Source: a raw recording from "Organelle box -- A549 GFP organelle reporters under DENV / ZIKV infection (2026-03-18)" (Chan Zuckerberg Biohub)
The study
Live human lung adenocarcinoma cells (A549), each well carrying one GFP-tagged organelle marker, were imaged in 3D every 6 h on a spinning-disk confocal, either uninfected or infected with dengue or Zika virus. The collection allows organelles and cell shape to be compared across these conditions.

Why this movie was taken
It is one of 8 Zika fields with this marker (well D3); there are also 8 dengue fields (C3) and 5 uninfected fields (B3). It was not chosen for what it shows and may be uneventful. Two grey panels show one field. Left: GFP-tagged VPS35, marking retromer/endosomes, as the archive's maximum projection, which may not span the whole cell depth; it is reduced in size, gamma 0.7, fixed contrast, and the brightest parts can saturate. Right: label-free phase, one plane. Scale 0.353 µm per pixel. Only 4 frames, at 0, 6, 12 and 18 h after the first; filming began an unspecified few hours after virus was added, dose not given. No channel reports which cells are infected. Cells can move, divide or detach unseen between frames. Bleaching, drift and focus are uncorrected; fields of one well may overlap and are not independent replicates.

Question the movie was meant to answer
Do the VPS35-GFP signal and the cells' number, shape or appearance in phase change over 18 h in a Zika-infected well, and if so, how?

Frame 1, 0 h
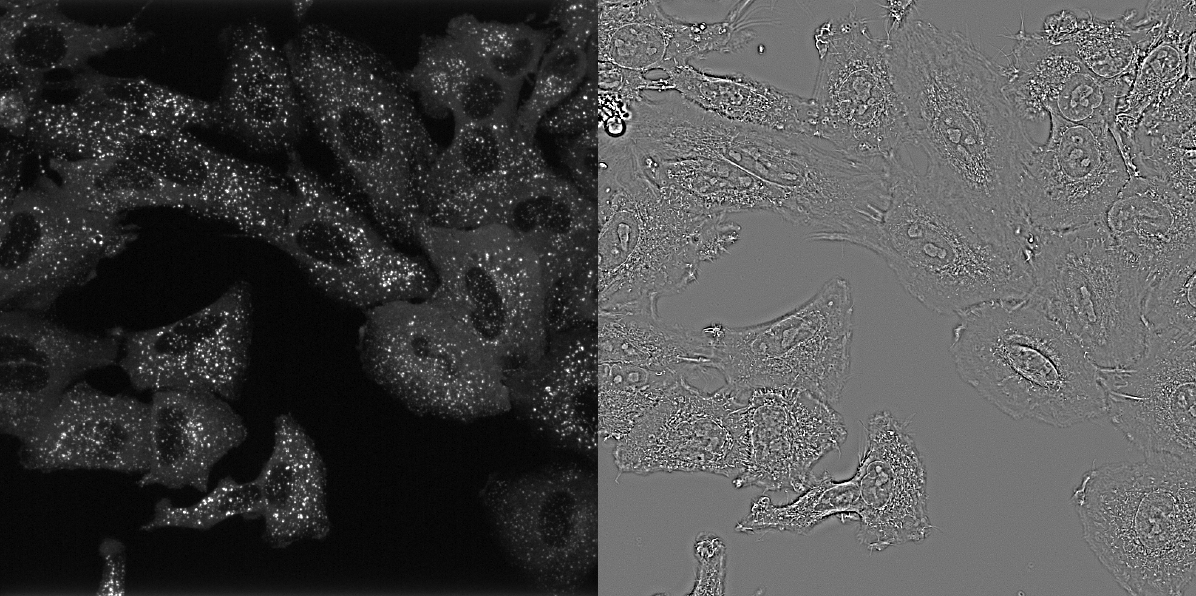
These A549 cells are running retromer traffic on many separate endosomes. VPS35 is the scaffold of the VPS26-VPS35-VPS29 trimer, which Rab7 and sorting nexins such as SNX3 recruit from the cytosol to endosomes, where it helps save receptors from lysosomal degradation and return them to the Golgi or cell surface. Both pools show here: VPS35-GFP forms hundreds of discrete puncta per cell over a diffuse cytosolic haze, and the haze is largely excluded from nuclei. Puncta lying over nuclei probably sit above or below them, merged by projection. Some cells gather brighter puncta beside the nucleus, while others scatter them widely, and the puncta-to-haze balance varies between neighbours.

Zika virus, in other work, enters by endocytosis, fuses from acidified endosomes and replicates on remodelled ER. The experiment therefore asks whether infection redistributes retromer endosomes, and whether cells round up, vacuolate or die.

At this first time point, already some hours after virus addition, most cells are flat and well spread, with clear nucleoli and broad contacts around open, cell-free substrate. Only a small refractile cluster at one edge suggests dying cells or debris. Widespread cytopathic damage is absent, but infection cannot be judged cell by cell, so this is a starting reference rather than an uninfected baseline.

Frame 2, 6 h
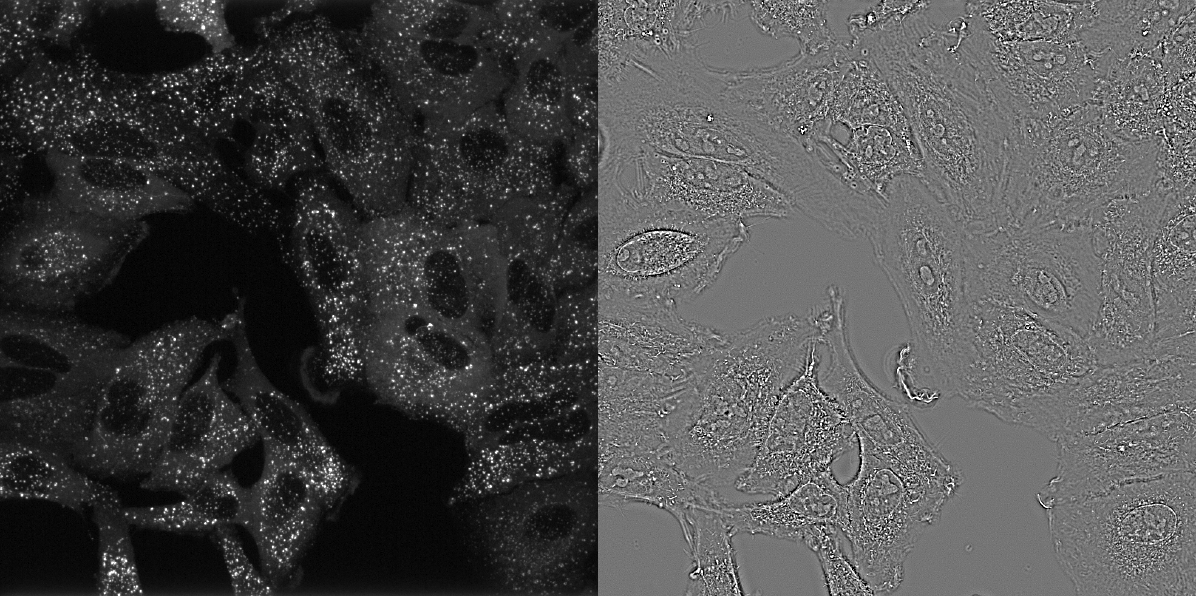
Over these 6 h the A549 cells remain motile and spread, and retromer remains assembled on endosomes. The groups on either side of the open substrate have changed shape and partly filled it, so cell-free area falls from about 30% of the field to about 20%. One cell at the gap draws out a long, thin process, while more narrow cells now occupy the lower edge. Migration and spreading probably account for much of this; division is possible, but no mitosis was caught.

Beside an elongated cell, a curved, phase-dense rim carries diffuse VPS35-GFP but few puncta. It is probably a ruffle at the front of a thin lamella: cytosolic retromer can fill it, whereas endosomes stay mostly in the thicker cell body, where this cell gathers bright puncta.

One of two neighbours with strong cytosolic haze has a round, VPS35-poor space at one end of its nucleus. A similar space, about 7 µm wide, was already there at 0 h, when phase outlined a single elongated nucleus reaching the same spot. A nuclear lobe not covered by cytoplasm is therefore likelier than a new vacuole, and this is not evidence of Zika-induced vacuolation. The refractile cluster has left its original place, and no widespread rounding or loss has followed.

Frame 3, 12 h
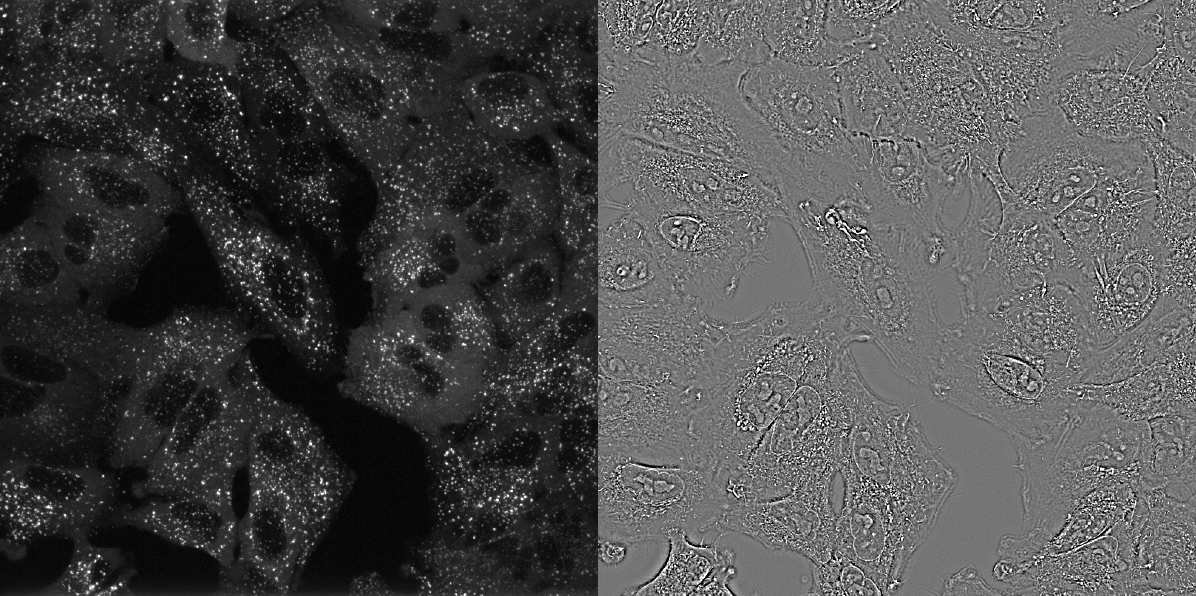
The A549 cells keep migrating and spreading, and their retromer endosomes are repositioned rather than lost. The elongated cell, if followed correctly, has moved its nucleus about 17 µm into the gap and away from the strongly hazy group. The rim seen at 6 h has gone from its old end, and a new phase-dense, ruffle-like fold lies at the opposite end. Its bright VPS35 puncta have changed sides too and are again packed toward the fold. Membrane activity and endosomes therefore reverse together, as expected if microtubule motors reposition endosomes when polarity changes. Refractile debris resting on the cell could look similar to the fold.

In the hazy group, two nuclear areas have become three groups of smaller, rounded or lobed ones, and at least two have endosomes clustered along one side. The extra group makes a division probable, with irregular nuclear reformation. In one cell, however, phase still outlines a single oval nucleus where VPS35-GFP shows two dark areas, so overlying cytoplasm may exaggerate the lobing. Zika causes multipolar spindles in HeLa cells (PMC5303270), and its replication vesicles gather on one side of the nucleus in A549 cells (PMC13288479). Clusters of lobed or multiple nuclei also occur in the uninfected well, so they do not mark infection here.

One cell in the group across the gap now has coarse phase granules around its nucleus, possibly vesicles or lipid droplets. Most cells remain attached and spread, so widespread cytopathic damage is still absent.

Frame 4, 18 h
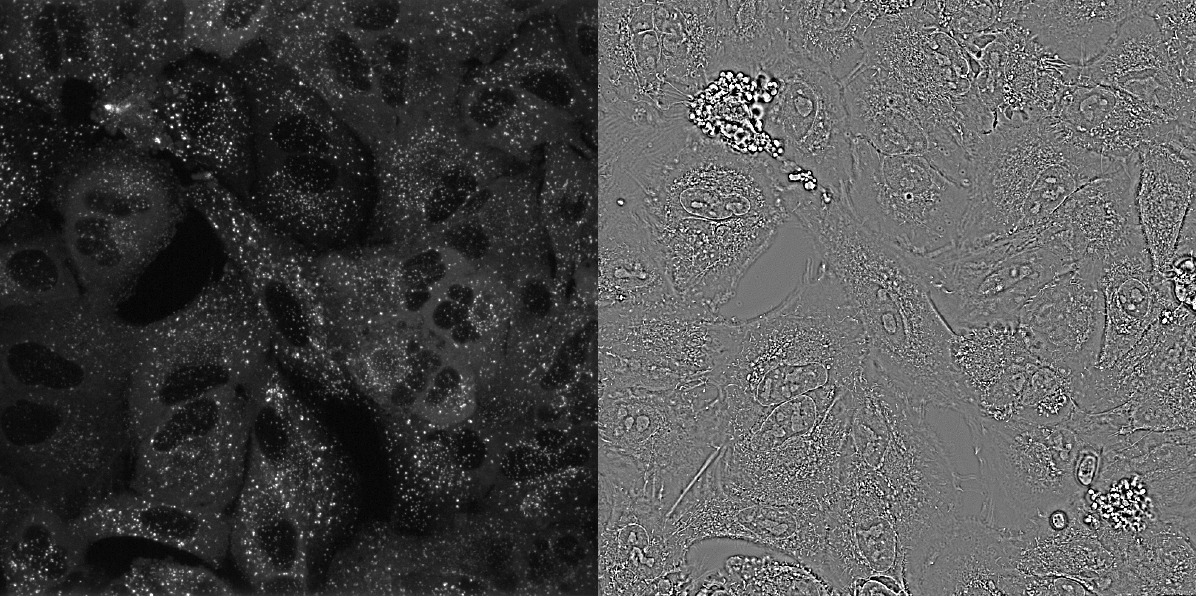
The A549 layer keeps closing its gap, while cell death now appears as two large clusters of refractile, bleb-like bodies where cells were spread at 12 h, with a smaller refractile body at the field edge. This resembles apoptotic fragmentation. One cluster overlies a blurred VPS35-GFP patch, probably dying-cell material, and a small VPS35-free hole has opened beside it, so a resident cell has probably been lost there. The other has no bright patch, and sharp puncta continue beneath it, so it probably rests on living cells; it may have drifted in. A similar cluster appears in a second field of this Zika well but not in three uninfected fields. That is compatible with viral killing, but the numbers are too small to exclude ordinary turnover.

In the strongly hazy group, lobed nuclei are still present, now in about four groups instead of three, so further division is possible. Endosomes gather beside them, in two places as a ring around a dim centre, perhaps the centrosome region. Zika builds a ring-shaped compartment around the centrosome in other human cells (PMC8699624), but nothing here identifies one.

The elongated cell has spread against its neighbours, and its bright endosome cluster has dispersed along the cell. Across the field, the punctate signal falls about 20% relative to the haze, after little change before 12 h. The haze stays steady and the remaining puncta are no broader, so bleaching or blur alone explains this poorly. Retromer leaving endosomes is possible, but a shift in the depth captured by the projection could also contribute.

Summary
Retromer assembles around VPS35 on endosomes and, in other work, rescues cargo from lysosomal degradation for return to the Golgi or cell surface. At 0 h, these A549 cells carried bright VPS35-GFP puncta over a cytosolic haze, and they were flat and attached around open substrate. By 6 h they had moved and spread into part of the gap, and a cell beside it held a phase-dense rim with haze but few puncta, probably a ruffle. By 12 h that cell, if followed correctly, had moved about 17 µm into the gap; a ruffle-like fold and its bright endosomes now lay at its opposite end. Lobed nuclear areas had multiplied in a hazy group nearby, where one rounded space was already present at 0 h. By 18 h the gap was nearly closed, those areas formed about four groups, and two refractile clusters suggested local cell death. Puncta persisted throughout but weakened relative to the haze, mainly after 12 h.

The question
Partly. VPS35-GFP stays punctate in all four frames. Its punctate signal relative to haze is steady to 12 h, then about 22% below its starting value at 18 h. A second Zika field and one dengue field fall 17% and 15% over 18 h, while three uninfected fields change by −4, +13 and −3%. Each condition is one well, so this is a lead, not proof of a viral effect. Cell-free area falls from about 30% to under 10%, but uninfected fields fill in too. More nuclei seem present by 18 h; migration into the field and division cannot be separated, and no mitosis was caught. Shapes change mainly through spreading and migration. Most cells remain attached, with two probable death clusters at 18 h and no convincing widespread vacuolation. In other work, Zika-infected A549 layers began to lose impedance only at around 24 h after infection at a high dose (PMC9431523), so limited damage does not exclude infection. Nothing can be attributed to Zika here, because infected cells are unmarked.

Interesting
1. Lobed or multiple nuclei increase in the hazy group from two nuclear areas at 6 h to three groups at 12 h and about four at 18 h, with endosomes gathered beside them. Division with irregular nuclear reformation is likely. Uninfected fields also contain such nuclei, so the shapes alone do not suggest Zika. I am fairly sure of the shapes, not the cause. Test with DNA, lamin, centrosome and Zika envelope staining, frequent imaging and counts against uninfected wells.

2. Puncta fade more than haze between 12 and 18 h, without becoming broader. Bleaching alone should dim both pools and blur should widen puncta, so retromer may be leaving endosomes, or the projection may capture a different depth. Confidence is moderate for the fade and low for its cause or any link to infection. Test by measuring puncta and haze in the full 3D stacks of all fields and in replicate wells, and by staining for endogenous VPS35, Rab7 and viral envelope.

3. Bright endosomes and a ruffle-like fold in one cell change ends together between 6 and 12 h, and the endosomes disperse by 18 h after contact with neighbours. Endosome position may follow migration polarity. Confidence is moderate for the pattern, low for the mechanism, because one cell was followed across 6 h gaps and the fold could be debris. Test with minute-scale imaging, a centrosome marker and dynein inhibition.

